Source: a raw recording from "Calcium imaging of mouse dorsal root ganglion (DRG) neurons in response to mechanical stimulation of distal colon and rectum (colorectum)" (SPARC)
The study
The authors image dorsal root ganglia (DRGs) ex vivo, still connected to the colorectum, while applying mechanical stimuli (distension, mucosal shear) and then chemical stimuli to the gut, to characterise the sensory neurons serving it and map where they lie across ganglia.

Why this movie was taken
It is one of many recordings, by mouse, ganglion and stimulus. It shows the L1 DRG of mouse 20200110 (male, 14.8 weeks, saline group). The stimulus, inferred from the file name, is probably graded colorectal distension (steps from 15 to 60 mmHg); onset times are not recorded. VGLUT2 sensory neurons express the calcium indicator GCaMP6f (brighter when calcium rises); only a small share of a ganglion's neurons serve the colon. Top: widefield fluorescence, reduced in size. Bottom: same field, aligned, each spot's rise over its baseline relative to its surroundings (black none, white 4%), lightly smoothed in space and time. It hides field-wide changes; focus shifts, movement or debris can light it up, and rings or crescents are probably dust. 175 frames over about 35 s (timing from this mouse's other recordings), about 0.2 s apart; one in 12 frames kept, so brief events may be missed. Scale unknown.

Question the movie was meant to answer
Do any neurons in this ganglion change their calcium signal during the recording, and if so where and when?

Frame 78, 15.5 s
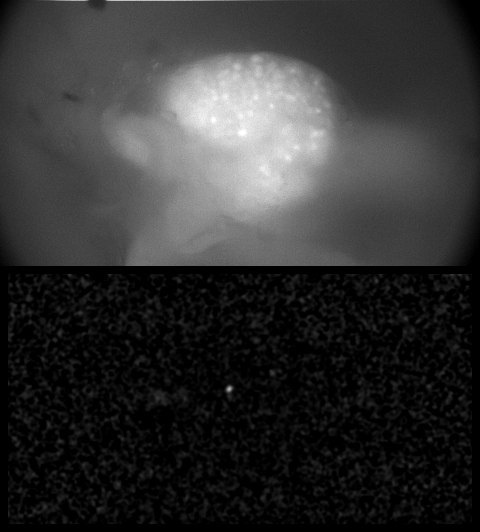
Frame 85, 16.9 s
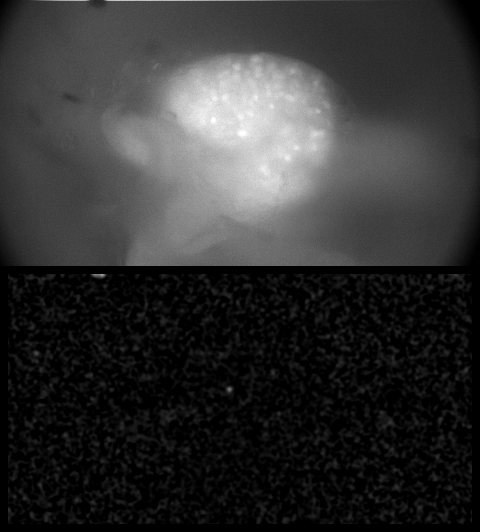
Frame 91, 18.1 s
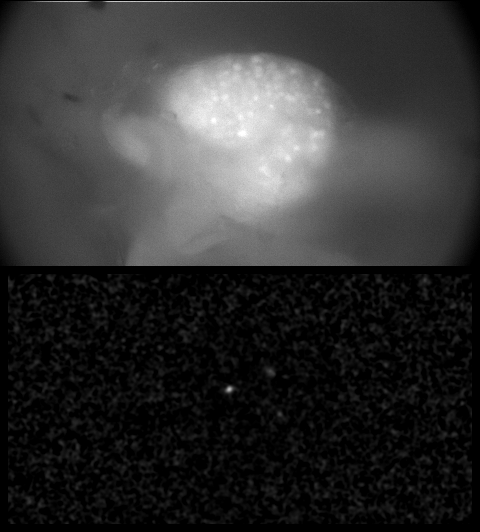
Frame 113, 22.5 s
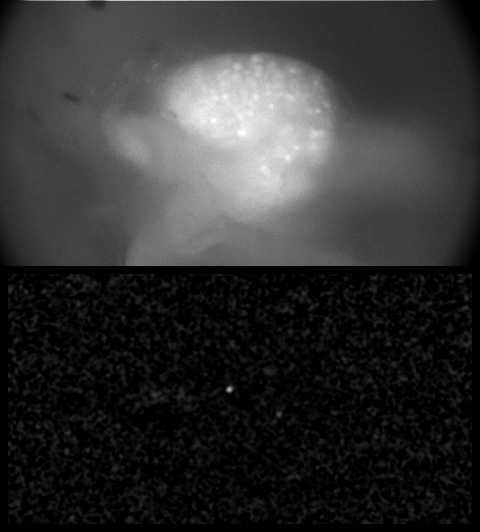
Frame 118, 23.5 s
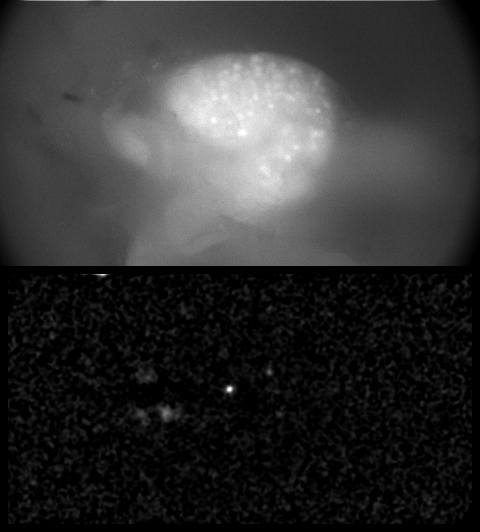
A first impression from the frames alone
Semi-regular bursts that speed up during the later presumed distension steps and slow afterwards. The notes put this neuron's local peaks at about 15.2, 18.1, 20.9, 23.3, 25.0, 29.0 and 33.0 s. The intervals are therefore roughly 2.9, 2.8, 2.4 and 1.7 s, then about 4 s twice. The contact sheets agree: the signal is strong at 14.9-15.5 s, weaker at 16.9 and 18.9 s, strongest at 20.9 and 23.5 s, and small at 33.0 s. None of these intervals is the 6.5 s spacing of the tissue shifts, so the cell has a faster rhythm than the presumed stimulus. An intrinsic burst generator (afterhyperpolarisation, subthreshold oscillation) could produce it. Alternatively the ending could be following colonic contractions: the slow-wave rate quoted in the notes (10-22 per minute) gives periods of about 2.7-6 s, which overlaps most of the intervals. Growth during steps 2-4 and decline after the last release would suit a slow summed drive with the rhythm riding on it. Seven peaks with smoothing are too few to prove a rhythm.

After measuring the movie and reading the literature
Waxing and waning nerve cell, no proven rhythm
One sensory nerve cell in the ganglion really does brighten and dim about seven times while the gut is probably being stretched in steps, but the timing is no more regular than simulated random firing, and the claimed speeding-up rests on one small bump.

What would settle the cause could not be tested here: there is no pressure or contraction record, no full-rate data and no repeat, and everything below rests on one cell in one recording.

That cell is real. Between two very bright somata in the middle of this L1 ganglion, a dimmer one is quiet for 14 s, then rises by up to 5% and waxes and wanes to the end. All seven peaks fall where the reader put them [5]. They survive independent registration and local background subtraction, surrounding spots do not share them, and motion predicts less than 1% [6]. None of 150 silent spots behaves this way [26]. Odd and even frames taken separately give the same six peaks, so the excerpting did not make those [31].

The seventh is the problem. The quickest interval, 1.7 s, needs a bump at 25.1 s that rises 0.4% above its trough [6] and vanishes in both half-sets [31]. Without it the intervals are 2.8, 2.8, 2.6, 5.6 and 3.8 s [11]: no speeding up. Simulated irregular firing under the same slow envelope gives as many peaks with equal or greater regularity in 13-17% of runs, or 28-35% using six peaks [19,31]. The same tests detect a simulated steady 2.8 s rhythm in 75-99% of runs [31], so their failure here counts; a rhythm of changing rate was not simulated. Against me, a cruder test with uniformly placed peaks gives P = 0.016 [11], and two other cells in this movie also have fairly even peaks [20]. Since one spike gives a transient about 1.3 s wide [29], 'burst' is itself an inference.

Corrected motion shows four displacements of about 5 s [19], agreeing with the published steps [12]; that they are distension is inferred. The peaks are not locked to the step spacing [31]. The cell starts late in step 2, climbs before step 4 and fades during it, so recruitment by distension is plausible but unproven. Of four other responding cells, three show no zero-lag beat with it and one is weakly opposed; one shows a lagged correlation beyond its null, uncorrected for many lags [11]. Contraction therefore stays open, and nifedipine is not listed [22]. In the shear movie this cell has no matching bumps [11]. In one L6 ganglion six of six bright spots show irregular separated bumps [26]; another distension movie is dominated by motion [31].

My reading (about 65%) is ongoing irregular discharge shaped by the indicator. Bursting colorectal afferents are already described: a review opened here reports it for Hibberd 2016 [28]. Only the accelerating rhythm would be new, and the evidence does not call for it.

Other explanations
(1) Bursting afferent type or intrinsic burst generator: about 0.18. FOR: low-frequency mouse colorectal afferents are reported to tend to fire in bursts [28]; 6 of 6 spots in another ganglion show discrete bumps [26]; counter-results listed above [11,20]. AGAINST: no regularity beyond the Poisson null [19,31]; no comparable bumps in the same cell during shear [11]. Irregular bursting is not separable from clumped irregular firing at this sampling.
(2) Ending following colonic contractions: about 0.12. FOR: no nifedipine is listed in the 2021 Krebs [22], unlike 2019 [21]; muscular afferents respond to contraction [25]. MIXED: 3 of 4 other responding cells are inside the shift null at zero lag (-0.15, -0.05, 0.08), 1 is outside with opposite sign (-0.38); the first of the three reaches -0.45 at lags of about 1-1.6 s, beyond its zero-lag-style null (-0.39), uncorrected for the many lags tried [11]. In 20200625 most of 15 pairs are weak, two are large (0.50, -0.62) [26]. Strongest motion periodicity is 6.9-8.6 s, the step spacing [19]. Contraction was not measured and need not move a distant L1 ganglion.
(3) Locking to step onsets/offsets: about 0.04; some turning points coincide, the peaks as a set do not [31].
(4) Motion, focus or bleed-through: about 0.01 [6,26].

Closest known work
Nearest opened: PMC6288476 (review, passages [25,28]), which reports Hibberd et al. 2016: low-frequency mouse colorectal afferents with flat distension responses tended to fire in bursts. Same: mouse colorectal afferents, ex vivo distension, clumped activity. Differs: intracellular recording; no 2-4 s rhythm in the passages read. Hibberd 2016 itself was searched for and not found [27]. Left as new: only the unproven accelerating rhythm.
PMC7991386 (opened, parts): same preparation and stimuli; no rhythm claim found.
PMC6513768 (opened, parts [13,21]): same laboratory, lumbosacral DRG; spikes resolved up to 4 Hz; Krebs with nifedipine.
PMC3791392 (passages opened [14]): maintained stretch gives maintained discharge of calcium transients in rectal afferent endings with nifedipine present; endings, not somata.
PMC11017743, PMC12140901 (abstract openings only [24], not opened): spontaneous or clustered DRG activity in inflamed or injured animals.

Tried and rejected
Motion and neighbour bleed-through rejected [6]. First registration [5] showed 0.5-1 px jumps that coincide with the top row going to zero; treated as one-pixel compensation in the decoded file, after which four step-like displacements appear [19] (inferred). The uniform-placement test (P = 0.016 [11]) speaks for regularity; I weight it less because it ignores the spacing imposed by smoothing and indicator decay, but I report it as contrary evidence. The first pass on 20200917 [20] read the wrong panel; redone [31]. In the shear movie an abrupt local fall of about 4-5% near 29 s at the target [11,26] suggests earlier sustained activity; noted, not pursued. Not runnable: full-rate traces, pressure or contraction, pharmacology.

